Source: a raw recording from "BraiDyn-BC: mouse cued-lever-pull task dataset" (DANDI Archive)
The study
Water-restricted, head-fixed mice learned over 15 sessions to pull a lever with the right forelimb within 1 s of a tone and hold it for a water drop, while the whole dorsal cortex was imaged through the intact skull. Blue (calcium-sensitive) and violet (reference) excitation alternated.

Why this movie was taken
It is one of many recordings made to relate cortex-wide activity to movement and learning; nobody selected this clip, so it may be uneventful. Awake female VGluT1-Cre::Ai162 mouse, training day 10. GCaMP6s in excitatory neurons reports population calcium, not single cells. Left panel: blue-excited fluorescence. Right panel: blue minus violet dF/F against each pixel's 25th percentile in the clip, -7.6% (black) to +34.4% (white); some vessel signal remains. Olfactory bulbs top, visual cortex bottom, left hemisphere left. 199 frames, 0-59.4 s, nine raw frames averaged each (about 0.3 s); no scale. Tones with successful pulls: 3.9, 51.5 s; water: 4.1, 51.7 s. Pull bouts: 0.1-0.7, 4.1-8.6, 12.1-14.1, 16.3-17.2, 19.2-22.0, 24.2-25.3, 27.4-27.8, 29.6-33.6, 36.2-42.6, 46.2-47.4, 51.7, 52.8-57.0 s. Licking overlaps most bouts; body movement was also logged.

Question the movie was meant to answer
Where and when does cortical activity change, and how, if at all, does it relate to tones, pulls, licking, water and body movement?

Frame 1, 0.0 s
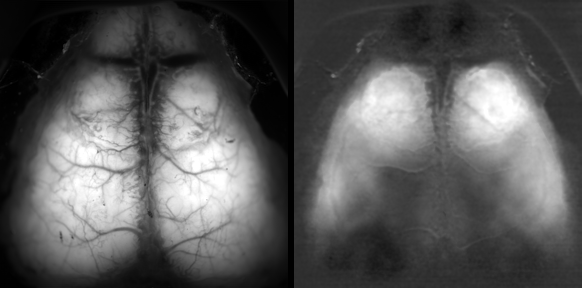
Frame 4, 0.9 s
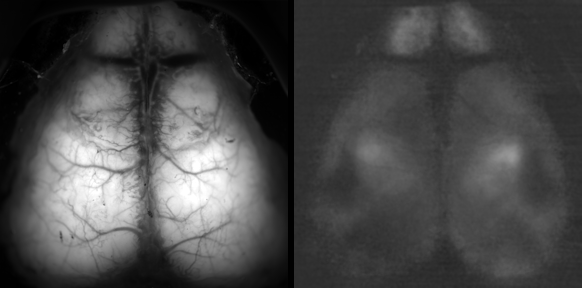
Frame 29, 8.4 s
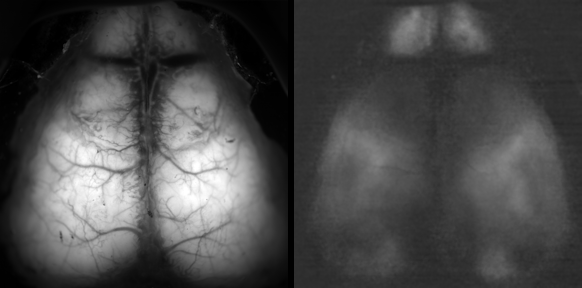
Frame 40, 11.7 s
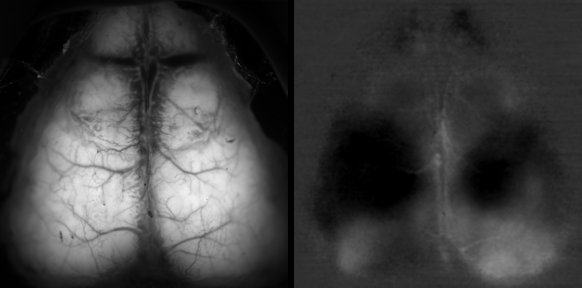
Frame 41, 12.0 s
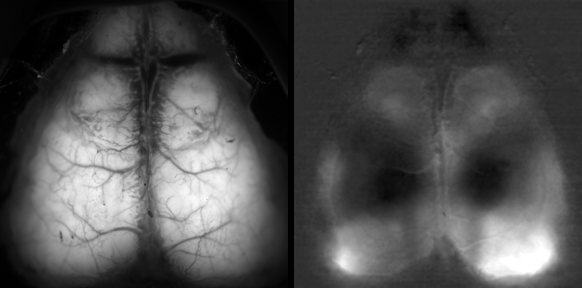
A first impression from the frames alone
At least two different surge maps are pooled as 'frontal-lateral activation'. Seen: at 0.0, 27.0 and 29.4 s most of each frontal lobe, including its medial part, is bright with a lateral rim, and limb somatosensory cortex is relatively low. At 50.4-50.7 s, and less strongly at 37.2 and 47.4 s, medial frontal cortex is weaker and the peak lies laterally and in mid-lateral cortex. Kinetics also differ: 27.0 and 29.4 s jump in about 0.3 s, whereas 37.2 and 50.4 s build over about 1 s. Inference: fast medial-frontal surges may be preparation or arousal, and slow lateral ones orofacial or limb engagement. This could explain why 'frontal activation' has no fixed relation to pulls.

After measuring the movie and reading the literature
Fast and slow frontal surges have different maps
In one minute of recording, surges at the front of a mouse's brain came either as a sub-second flash that included the middle or as a slower rise centred at the side, although across five recordings they look more like a range than two separate kinds.

What is seen. In this one-minute clip the frontal surges do have different maps. In three fast surges (19.2, 27.0, 29.7 s) medial frontal cortex rises 0.85-0.95 as much as mid-lateral cortex; in three slow ones (37.2, 47.4, 51.0 s) only 0.37-0.52 as much, and region jitter does not close the gap. Fast surges rise in 0.26-0.61 s, slow ones in 0.79-1.44 s. Brain motion and blood-flow correction do not explain it. The pairing of speed with map is loose: the 19.2 s surge is fast but covers the whole cortex and peaks in visual cortex.

What went against a two-class reading. Over 71 surges in five awake movies the medial-lateral balance forms one hump, not two, and the early phases of fast and slow surges overlap, though fast ones are still more medial (p=0.004). Medial balance falls as rise time grows (rho -0.63, and within amplitude bands), but within single movies this is significant in only two of five, borderline in this one. A range governed by how long the drive lasts is the simplest account (about 60%). Amplitude alone is unlikely.

Relation to movement. All four fast surges here peak within -0.4 to +0.1 s of a pull onset, and 15 of 21 across movies peak near a pull or lick onset (5.8 by chance). At first this seemed to separate them from lateral surges, which peak later. Timed by onset it does not: 14 of 20 fast and 21 of 24 slow surges begin around movement (chance 7.2 and 7.6). One movie gives 12 of the fast surges and is not significant by onset (7 of 12). Fast surges occur at just 12 of 66 pull onsets. So pooling maps may add to the loose relation between frontal activity and pulls, but this was not shown, and preparation, arousal or orofacial roles are untested without video.

Caution. Nine-frame averaging hides order below 0.3 s, and the fast surges are as narrow as the binning and indicator allow. Tall, narrow, bilateral peaks are also how interictal-like events were recognised in other GCaMP6 mice (PMC5604087); six of 21 fast surges lack a logged movement. The dataset paper reports no such activity (its Fig S2 could not be viewed). I put this at about 20%.

Source. The paper already describes brief secondary motor and longer primary motor/somatosensory activity around pulls in one session's averages (Fig 7b text). What is left as new is that single surges differ in map, with medial share tied to speed: a new case of a known kind.

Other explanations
1. Two discrete surge classes (about 20%). For: disjoint ratios in this movie (3 v 3); tall narrow MF peaks (21-23%, 0.7 s) with the next narrow peak at 6% in the main movie, and a similar gap in one or two others. Against: over 71 events the balance index is best fitted by one component (BIC -8.1, 4.3, 9.3 for 1, 2, 3); with rise time the fit is inconclusive (390, 400, 386); the absolute peak index does favour more components (23.4, 17.9, 9.1), but carries the preceding baseline. 
2. One trajectory set only by time since onset (about 30%, overlapping the best explanation). For: early-phase balance of fast and slow events overlaps heavily, though still more medial in fast (p=0.004); MF fades faster than ML in pull-aligned means of all five awake movies; 29.4 s, mid-rise, correlates 0.73 with the 50.7 s map; 27.0 s drifts toward it in decay (0.41 to 0.59) at a few percent dF/F. Against: the 36.2 and 46.2 s bouts and the 50.4 s surge show no strong medial phase at 0.3 s sampling.
3. Interictal-like discharges of a GCaMP line for some fast surges (about 20%). For: 14-40%, 0.5-0.9 s, bilateral, decay at indicator speed; 12 per minute in one mouse; 6 of 21 without logged movement. Against: locking to movement in most, varied maps, the dataset paper's statement of absence. No LFP; cannot be settled.
4. Amplitude alone (<10%): largest surge (51.0 s) is lateral.
5. Motion, blood-flow correction or averaging (<5% for the maps): see; nine-frame averaging hides order below 0.3 s and sets the minimum width, but does not create a different map. The 60 s excerpt makes class frequency unreliable.
6. Rebound from quiet: trough depth does not predict balance (rho 0.08, p=0.5).

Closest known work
Nearest: PMC12307678 (opened): same data and task; MOs brief, MOp/SSp longer, in averages of one session. Left as new: single-surge maps differ, and medial balance follows rise time. 
PMC5604087 (opened at passages): brief, large bilateral antero-lateral events told apart by prominence versus width; same look, but aberrant, mostly Ai93; directly Cre-driven Ai95/Ai96 had none; Ai162 not found in the passages. 
PMC12871110 (opened at passages): 17 wide-field motifs around forepaw movement, one moving from lateral to medial sensorimotor cortex; multiple maps are known, this fast/slow relation was not seen in the passages. 
PMC9671502 (opened at passages): self-initiated lever pulls, motor cortex changes seconds before; averages. 
PMC10120783 (opened at passages): M2 larger role in spontaneous starts, mostly connectivity; locomotion. 
PMC8285666 (abstract only): distinct regions in fast and sustained phases of delayed licking; cue-driven.

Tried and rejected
Rejected by my own test: that fast surges mark movement onset while lateral ones come later; with onset timing both start around movement. Also not upheld: two discrete map classes, rebound from a suppressed baseline, and 'fast surges are never cued': 4 of 21 peak within 1 s after a tone, all in other mice (and 6 of 24 slow); for the 0.0 s event here the preceding tone history is unknown. Motion and subtraction artefact rejected. Same mouse, day 9: the 40.2 s surge correlates 0.53-0.56 with the 27.0 and 19.2 s maps, 0.19 or less with 37.2, 47.4 and 50.7 s, but only 0.29-0.30 with 0.0 and 29.7 s, so the map repeats only moderately. Other mice were aligned by shifting regions only; maps not correlated directly.

